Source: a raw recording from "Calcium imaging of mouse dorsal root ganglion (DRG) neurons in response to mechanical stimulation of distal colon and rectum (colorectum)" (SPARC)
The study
The authors map which thoracolumbar and lumbosacral DRG neurons serving the distal colon and rectum (colorectum) are sensitive to chemical stimuli (acidic hypertonic solution, inflammatory soup). Mechanical stimuli, distension and mucosal shear, were applied first.

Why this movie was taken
It is one of many recordings made across ganglia, mice and stimuli, not chosen for what it shows. It films the T13 ganglion of mouse 20200608 (female, 19.5 weeks, zymosan group), live ex vivo and still connected to the colorectum. VGLUT2 sensory neurons express GCaMP6f (brighter when calcium rises); only a small share of a ganglion's neurons serve the colon. The stimulus, inferred from the file name, is probably graded distension (steps from 15 to 60 mmHg); onset times are not recorded. Top: widefield fluorescence, reduced in size. Bottom: same field, aligned, showing each spot's rise over baseline relative to its surroundings (black none, white 4%), lightly smoothed in space and time; field-wide changes are hidden, and focus shifts, movement, debris or dust can also light it up. 175 frames, one kept in 12 of 2100, about 35 s (timing estimated from this mouse's other recordings); brief events can be missed. Scale unknown.

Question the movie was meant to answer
Do any neurons in this ganglion change their calcium signal during the probable distension, and if so which and when?

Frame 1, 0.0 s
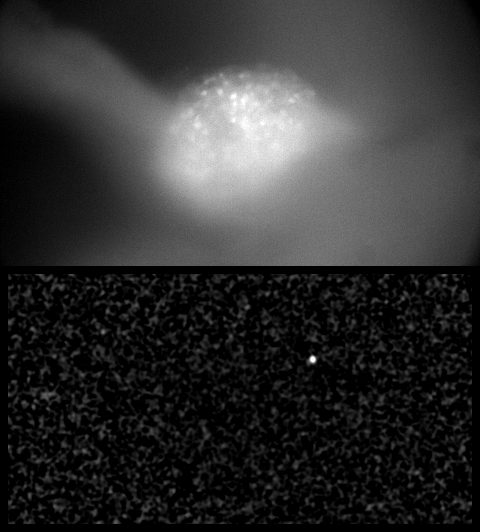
The T13 ganglion holds the cell bodies of sensory neurons whose axons run in the nerve to peripheral targets and through the dorsal root to the spinal cord. In this preparation the link to the colorectum is kept. When the gut wall stretches, mechanically gated channels in the colonic endings of responsive afferents depolarize them. Spikes travel inward and can invade the soma, where voltage-gated channels admit calcium and GCaMP6f brightens. The probable distension steps ask which of these few colonic neurons fire, and at what point; earlier zymosan treatment may have changed their excitability, but one recording cannot show that.

Most neurons are now at their baseline. VGLUT2 somata glow as a crowded cluster along the ganglion's in-focus upper margin, while deeper cells blur into haze and nerve or root tissue tapers from both ends. This resting glow reflects reporter level and resting calcium, so a bright soma is not necessarily a firing one. One soma-sized spot at the upper right shoulder of the cell cluster already stands well above its baseline, probably a neuron with raised calcium. Whether it is spontaneously active or already driven by stretch cannot be told, since stimulus onset is unknown, and later frames must show whether it decays like a calcium transient.

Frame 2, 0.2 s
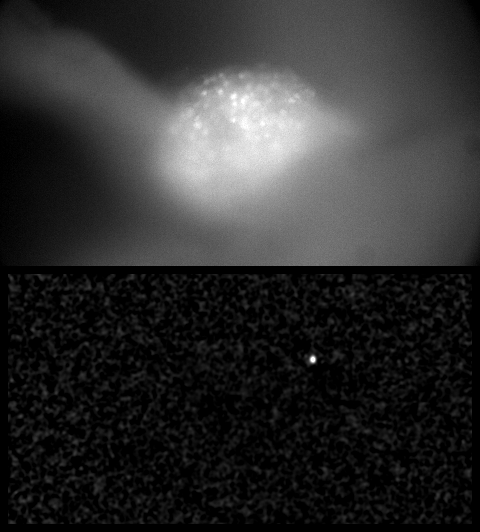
The ganglion has not visibly changed its activity over this fifth of a second. The one neuron at the shoulder of the cell cluster probably still holds raised calcium, since its soma-sized spot stays as strong as before and in the same place, and no other soma has joined it. This persistence is expected: a DRG soma clears calcium through pumps, exchangers and stores, and GCaMP6f in large cell bodies usually takes from several tenths of a second to seconds to fade. The steady signal therefore cannot separate ongoing spiking from the slow tail of an earlier burst, and because the spot is at the top of the display scale, a small rise or fall could be hidden. The fainter background speckle away from the neurons is noise, not a loss of calcium. Nothing yet ties this cell to colonic stretch.

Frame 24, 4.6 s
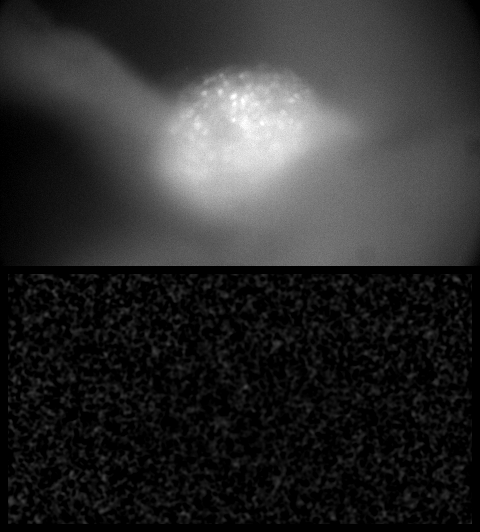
The shoulder neuron has finished one calcium transient and then fired again. Its signal falls from the top of the scale to a faint trace by 1.6 s and is lost in the noise near 2.2 s. It returns in the same soma from about 2.6 s, peaks at 3.2 to 3.4 s at roughly half the first height, and is back near baseline by 4.6 s. Repeated rise and fall in one fixed, soma-sized place supports real calcium entry and clearance over dust or a lasting focus shift, especially as neighbouring somata do not change with it. The second rise takes nearly 1 s. In a similar preparation GCaMP6f could follow single spikes at up to 4 Hz (PMC6513768), so a short train of spikes is more likely here than one spike, with fewer spikes than in the first event.

Intermittent firing could be spontaneous discharge or an afferent reacting to gut wall tension, and without stimulus times the two cannot be separated. A second neuron among the central somata probably begins to gain calcium: a soma-sized spot is just traceable from about 1.8 s and plainer from 3.2 to 4.0 s. It is weak, but it persists in one place. The rest of the ganglion stays at baseline.

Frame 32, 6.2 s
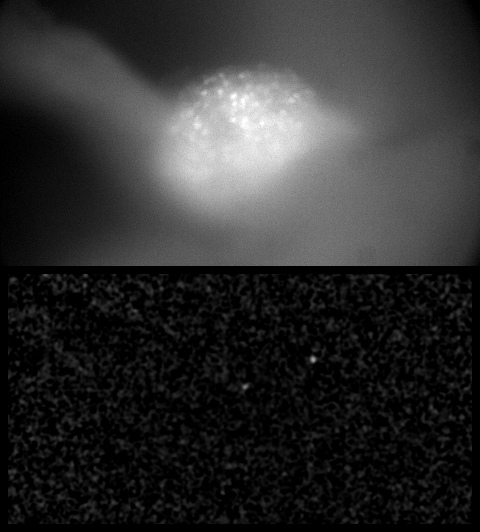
The shoulder neuron has fired again. Its soma is indistinguishable from noise through 5.4 s, starts to rise at 5.6 to 5.8 s, is clear at 6.0 s and brighter at 6.2 s, so calcium has been entering faster than it is cleared, or the reporter is still catching up. By 6.2 s the rise matches the height of the second one, which fits a similar number of spikes reaching the soma. A third episode in the same cell, again about 3 s after the one before, makes repeated bursting more likely than dust, but such a rhythm could be spontaneous as easily as stretch-driven.

The faint central spot now looks more like a second active neuron: it is present throughout from 4.6 s and strengthens slowly to 6.2 s, over a bright soma. Such a creeping rise could reflect low-rate firing whose calcium accumulates, though a slight focus shift of this bright cell could mimic it. The two cells' different time courses argue against a single shared burst. Other somata stay at baseline.

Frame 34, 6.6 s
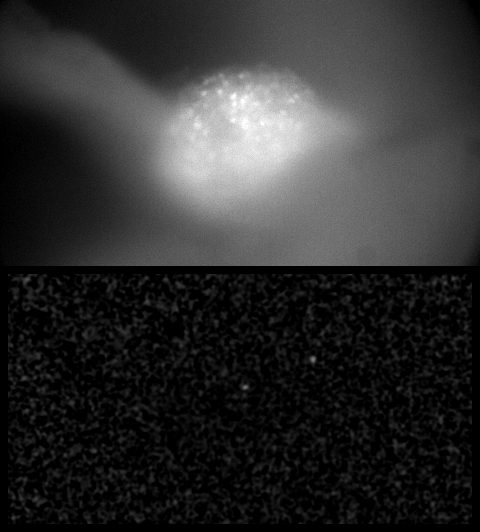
The shoulder neuron has stopped gaining calcium and is probably clearing it again. Its soma holds about the same level from 6.2 to 6.4 s and is dimmer by 6.6 s, so this third episode looks like a brief burst, with no sign of sustained discharge. The peak is close to that of the second episode and about half that of the first (roughly 5% over its surroundings against 10%), which suggests fewer spikes than in the first event. The three peaks are evenly spaced, about 3.1 s apart. A single dimmer frame is thin evidence, and the next second should show whether the decline continues.

The central neuron does not follow this fall: its weak signal stays at about the same level. Calcium entry roughly balancing clearance during low-rate firing could hold it there, but so could a small lasting focus change over that bright soma. Because one spot fades while the other stays, a movement shared by the whole ganglion is a poor explanation for both. No other soma has joined, so nothing yet suggests a distension-evoked response across several neurons.

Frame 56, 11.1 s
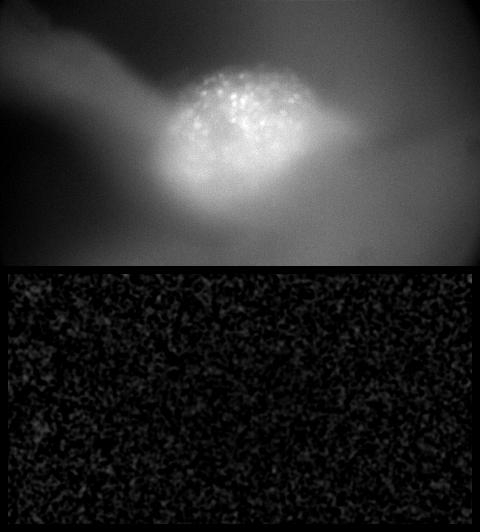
The shoulder neuron has cleared its third calcium load, and a different neuron has briefly become active. The shoulder soma is back in the noise by 7.4 s, confirming the decline suspected at 6.6 s. It shows no fourth rise around 9.4 s, where the even 3.1 s spacing would put one, so that rhythm has stopped, although a very short event could be missed.

A third soma, slightly deeper inside the cluster from the shoulder cell, rises abruptly at 8.0 to 8.2 s, dips at 8.6 s, peaks again at 9.1 s, is at about half height at 9.7 s and is lost by 10.3 s. Two peaks within 2 s, with a sharp start, fit two closely spaced groups of spikes followed by calcium clearance. Its slightly spread signal may mean a cell just out of focus. The central neuron's signal weakens after 7.0 s, recovers partly at 8.4 to 8.9 s and is gone by 9.9 s, so it was not a lasting focus change.

All three are at baseline by 11.1 s. Their activity overlaps but starts, peaks and ends at different times, which looks more like independent firing than a synchronous stretch response, though differing thresholds could also stagger afferents.

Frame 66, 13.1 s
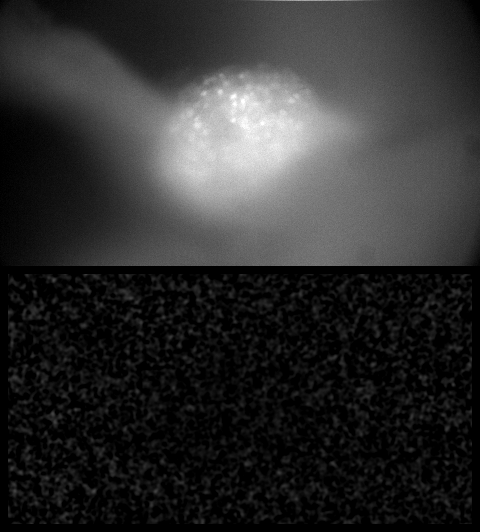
The ganglion is quiet: no soma shows a calcium rise that stands out from noise between 11.1 and 13.1 s, and the shoulder, central and third neurons all stay at baseline. The flicker outside the ganglion changes place from frame to frame, so it does not report firing.

This silence shows that none of the three cells was in strong, sustained discharge, and that their earlier activity was episodic. For the shoulder neuron, the gap since its third episode is now more than twice the earlier interval of about 3 s, which further weakens the idea of a regular rhythm. Slowly adapting distension afferents would be expected to keep firing during a held, above-threshold stretch, so the gut may be unstretched or below threshold, or these cells may not serve the colon. Low-rate firing with too little somatic calcium to detect remains possible.

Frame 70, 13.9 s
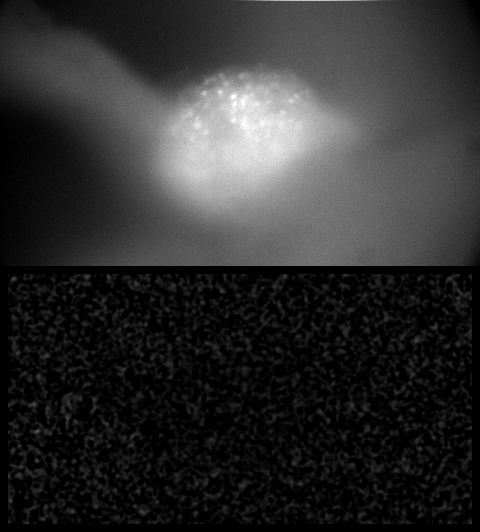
The ganglion stays quiet: from 13.1 to 13.9 s no soma shows a calcium rise above the noise, and the shoulder, central and third neurons all remain at baseline. The weak speckle in the dim area beside the ganglion is no stronger than the flicker elsewhere and does not lie over the neuron cluster, so it does not report firing.

With nothing detectable since about 10.3 s, the silence has now lasted over 3 s, longer than the transients seen earlier took to fade, so those cells have probably cleared the calcium from their earlier activity. A new burst like the shoulder neuron's first should therefore stand out clearly. No neuron in focus appears to be responding to a pressure step now, but without onset times this could mean no step has occurred, the stretch is below threshold, or the responsive cells are elsewhere or too deep to resolve.

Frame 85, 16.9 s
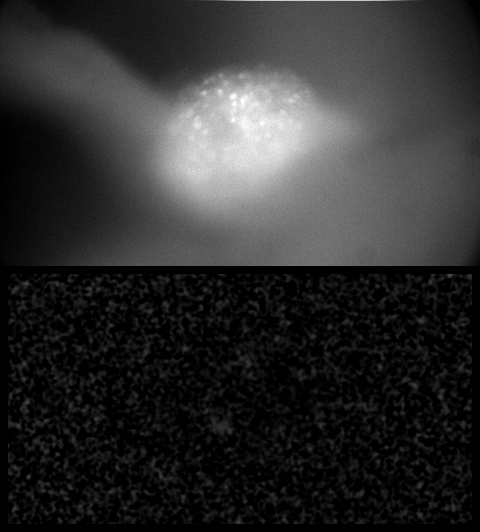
The ganglion's silence is probably ending, with a weak calcium rise in a neuron not seen active before. No soma stands out from noise through 15.3 s. A faint patch then emerges at 15.9 s in the hazy part of the ganglion, below the in-focus cluster, is clearer at 16.5 s and still there at 16.9 s. It is about twice as wide as an in-focus soma, which fits a cell below the focal plane whose light is scattered by overlying tissue, so the true calcium change could be larger than this small signal suggests. A focus shift of the ganglion remains possible, but no other soma changes with it, and a decay like the earlier transients would favour firing.

A fainter rise among the upper in-focus somata at 16.5 to 16.9 s may be another cell, but it barely exceeds the flicker. It lies about three soma widths from the central neuron, which stays at baseline, as do the shoulder and third neurons. Near-simultaneous rises could reflect a shared stretch input or a shared movement, and this weak pair cannot distinguish them.

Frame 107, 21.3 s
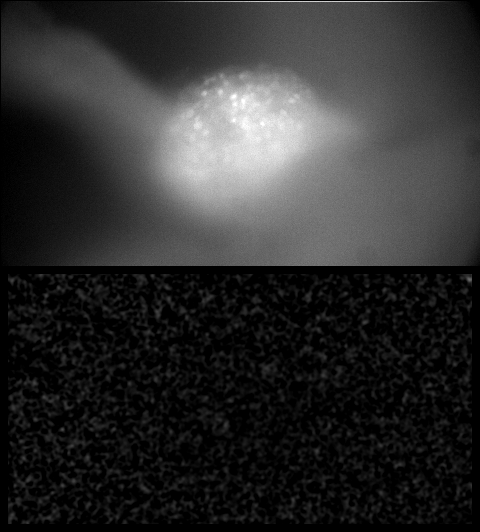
The deep neuron, if the hazy patch is one, probably held slightly raised calcium for several seconds and is now losing it. The weak signal below the in-focus cluster stays at about the same level from 16.9 to 20.9 s and drops by 21.3 s. Lasting about 5 s, it outlives the third neuron's 2 s transient and lacks a sharp peak. A plateau like this could come from low-rate firing that keeps calcium entry close to clearance, as a slowly adapting stretch afferent might show, or from slow clearance in a large soma. The drop at 21.3 s coincides with a small displacement of the ganglion, so the decay I hoped would settle it is only suggestive.

The ganglion first moves abruptly, by a very small distance, at 19.1 s and stays displaced. A pull from the distending gut is one possible cause, though handling or flow would look the same, and no in-focus soma brightens with the move. The faint rise among the upper somata is lost by 18.3 s. From about 20.9 s another weak patch is just traceable inside the cluster. The shoulder, central and third neurons stay at baseline, with no sign of a coordinated distension response.

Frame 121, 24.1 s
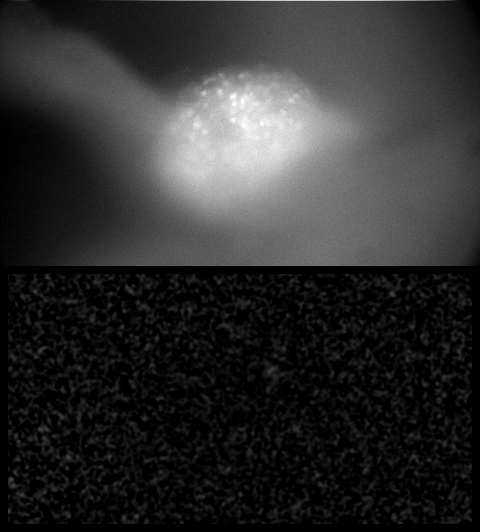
One neuron inside the cluster is probably holding slightly raised calcium, while the deep neuron has returned to baseline. A weak, soft patch on the shoulder side of the central somata, barely visible at 21.3 s, is clearer by 21.7 s and stays in the same place through 24.1 s, with no sharp peak. It is about twice as wide as an in-focus soma, so the cell probably lies below focus, and it sits about two soma widths from the third neuron, so it is a different cell. Two to three seconds of weak, level signal fits a low firing rate at which calcium entry roughly matches clearance. It appears while the ganglion is slightly displaced, so a focus change is possible. However, it stays when the ganglion moves most of the way back at 23.9 s, and the other somata show no matching change.

The deep patch, still faintly traceable at 22.1 s, is lost by 22.5 s and does not return as the ganglion moves back, which favours a passing calcium rise over simple displacement. The displacement lasted about 5 s, the length of one pressure step in similar experiments (PMC6513768). That makes a distension step a plausible cause, but the shoulder, central and third neurons stayed silent through it, and one weakly active cell gives little support for a strong response here.

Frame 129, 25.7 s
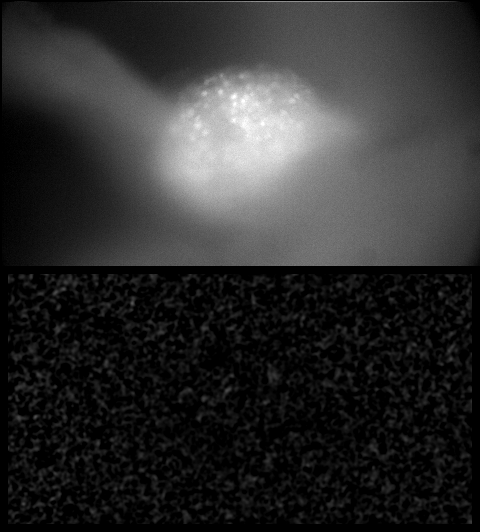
The weakly active neuron inside the cluster probably still holds raised calcium. Its soft patch keeps a faint, nearly level signal from 24.1 to 25.3 s, dips slightly at 25.5 s and is still there at 25.7 s. With its start near 20.9 s, the episode has lasted about 5 s, longer than the third neuron's 2 s double burst and without its clear peaks. Such a plateau fits low-rate firing in which calcium entry keeps pace with the pumps and exchangers, though slow focus drift of a cell below the focal plane would look similar.

Faint new specks near the central and far-side somata appear at 25.7 s, just as the ganglion is abruptly displaced again at 25.5 s, so the movement is a likelier cause than firing. The shoulder and deep neurons stay at baseline. No group of somata has risen together, so a distension response is still not apparent, though the displacement itself could be an early sign of the gut being stretched.

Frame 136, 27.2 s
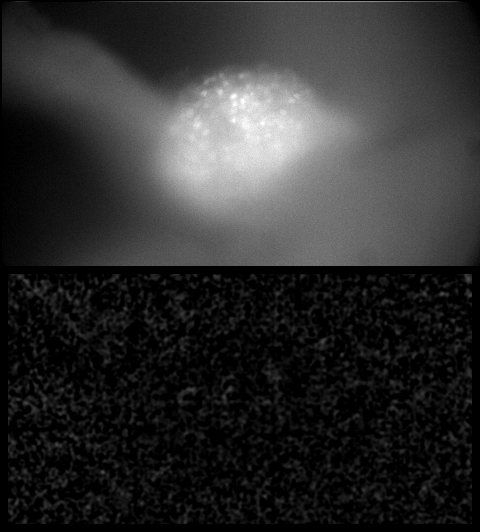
The weakly active neuron inside the cluster still holds raised calcium: its soft patch strengthens slightly at 25.9 to 26.1 s, weakens by 26.6 s and stays faint but present to 27.2 s. A few more spikes could have briefly topped up its calcium before clearance took over again, but the change is small and the tissue is displaced, so this is tentative.

The faint specks near the central and far-side somata have become thin arcs by 27.0 to 27.2 s. A soma filling with calcium should brighten across its body. Crescents that appear exactly when the ganglion shifts are more likely dust on the optics, which stays still while the tissue moves, so they are not evidence of firing. The displacement has held since 25.5 s. It might come from the gut being stretched, but nothing here shows the gut directly. The shoulder, central and deep neurons remain at baseline, and no neuron has started firing clearly with the displacement.

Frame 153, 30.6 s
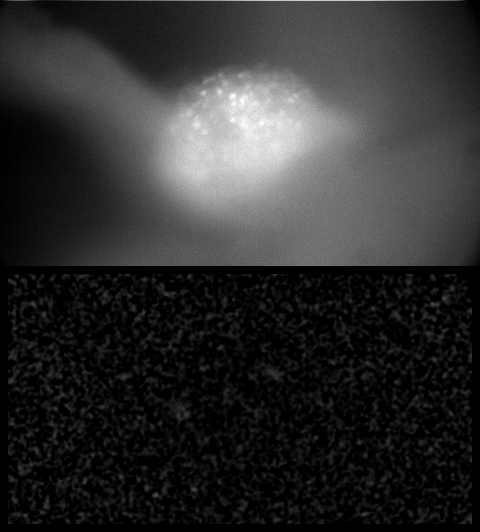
The weakly active neuron inside the cluster is probably still receiving calcium. Its soft patch stays faint but traceable from 27.2 to 29.4 s and is slightly clearer at 30.0 and 30.6 s. Raised since about 21 s with small dips, it outlasts what a single burst followed by clearance would normally give, so occasional spikes are more likely, though slow focus drift in that cell could look similar.

The arcs persist to 30.0 s and vanish together by 30.6 s as the ganglion moves back, as expected of dust on the optics. The cluster neuron's patch survives the return, so it is not simply a product of the displacement. This second displacement also lasted about 5 s, like the first, and the pair resembles successive pressure steps, but that is an inference. The shoulder, central and third neurons were silent throughout it.

A faint, soft patch beside the far-side somata, traceable from about 29.8 s and plainer at 30.6 s, may be another neuron starting to fire below focus. It begins before the ganglion moves back, which weakens movement as its cause, but it needs to persist. No coordinated response across somata is apparent.

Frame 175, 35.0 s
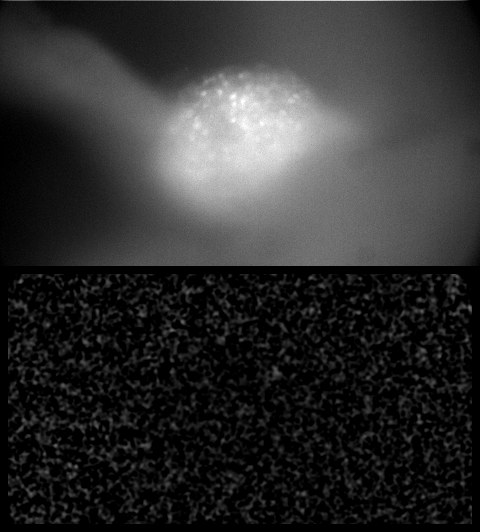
Four sites probably carry raised calcium in this last stretch, each with its own time course. A compact, soma-sized spot appears beside the central somata at 31.0 s, peaks at 31.8 s and is gone by 33.0 s. It keeps its place while it rises and falls, which fits a short burst in an in-focus neuron better than passing debris. It lies about three soma widths from the central neuron seen earlier, so it is a different cell. It starts about half a second after the ganglion moved back, so a response to release of stretch is one possible reading, resting on a single event. A second small spot then appears at the central edge of the cluster neuron's patch at about 32.2 s, is clearest at 33.4 to 34.0 s and fades by 34.6 s, probably another in-focus soma firing weakly. The broader cluster patch also strengthens, standing clearest at 33.4 and 34.2 to 34.4 s, so further spikes probably topped up its calcium. The soft patch beside the far-side somata persists, strongest from 30.8 to 31.8 s and then slowly weakening to 34.2 s, which makes a neuron below focus more likely than a momentary shift. Noise is stronger at 35.0 s, so the fading there is not secure evidence of clearance.

The shoulder neuron stays silent. Across the movie, a few neurons probably show calcium rises, but they are staggered. Without stimulus times, this could be spontaneous firing or afferents with different thresholds, so no distension response is established.

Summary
T13 sensory neurons carry signals from peripheral endings to the spinal cord. Spikes that invade the soma open voltage-gated calcium channels, GCaMP6f brightens, and pumps, exchangers and stores then clear the calcium. Most somata stayed at baseline here. The shoulder neuron gave three evenly spaced transients, peaking near 0.2, 3.3 and 6.3 s; the last two were about half the height of the first. It was silent after 7.4 s. The central neuron held a weak rise from about 2 to 9.5 s, and a third soma gave a double-peaked transient from 8.0 to about 10 s. The ganglion was quiet from 11.1 to 15.3 s. Later came a deep patch (15.9 to 22 s), a patch inside the cluster (about 21 s to the end), a far-side patch (29.8 to 34.2 s), a clear compact spot (31.0 to 33.0 s) and a weaker small spot (32.2 to 34.6 s). The three soft patches could be low-rate firing below focus, but focus drift could produce some of them.

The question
The movie answers this partly. The shoulder neuron almost certainly changes its calcium. The third and central neurons and the compact spot at 31.8 s are probable; the soft patches are tentative. Distension is not shown to cause any of them, because stimulus times are missing and the strongest event was under way at the first frame. The ganglion was, however, displaced abruptly for about 5 s twice, at 19.1 to 23.9 s and 25.5 to 30.5 s. Similar moves occur in a neighbouring probable-distension recording of this ganglion but not at those times in its shear recording, and steps of 5 s are used in such experiments (PMC6513768). They may therefore mark two pressure steps. If so, the shoulder, central and third neurons were silent during both, which argues against a response to those steps. Spontaneous firing, or input from other tissues, remains possible.

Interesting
First, the shoulder neuron's three transients, about 3.1 s apart, were followed by more than 27 s of silence. This could be intermittent spontaneous discharge or an adapting afferent; an afferent graded with pressure should not fall silent as steps rise. I am sure of the pattern, not of its cause. Pressure-synchronized trials, unstimulated controls and cutting the colonic nerve would separate these.

Second, neurons may differ in firing mode: the shoulder and third cells gave brief transients, while the cluster patch stayed weakly raised for about 14 s. That could reflect low-rate firing or slower calcium clearance. My confidence is low because focus drift could mimic it. The third neuron's site was strongly active for about 14 s in the neighbouring probable-distension recording, so if it is the same cell its output varies between trials. Simultaneous soma recording, or a calcium-insensitive reference dye, would test these readings.

Third, neighbours of the clearly active somata did not brighten with them. In other work, colitis raised neuron-to-neuron coupling in DRGs from 0.7% to 12.1% of neurons (PMC4602093), and after injury coupled neighbours were seen activating together (PMC5799123). This movie shows no clear sign of that, but weak coupling could be missed and it is one recording. Comparing zymosan and control ganglia, with and without gap-junction blockers, would test it.

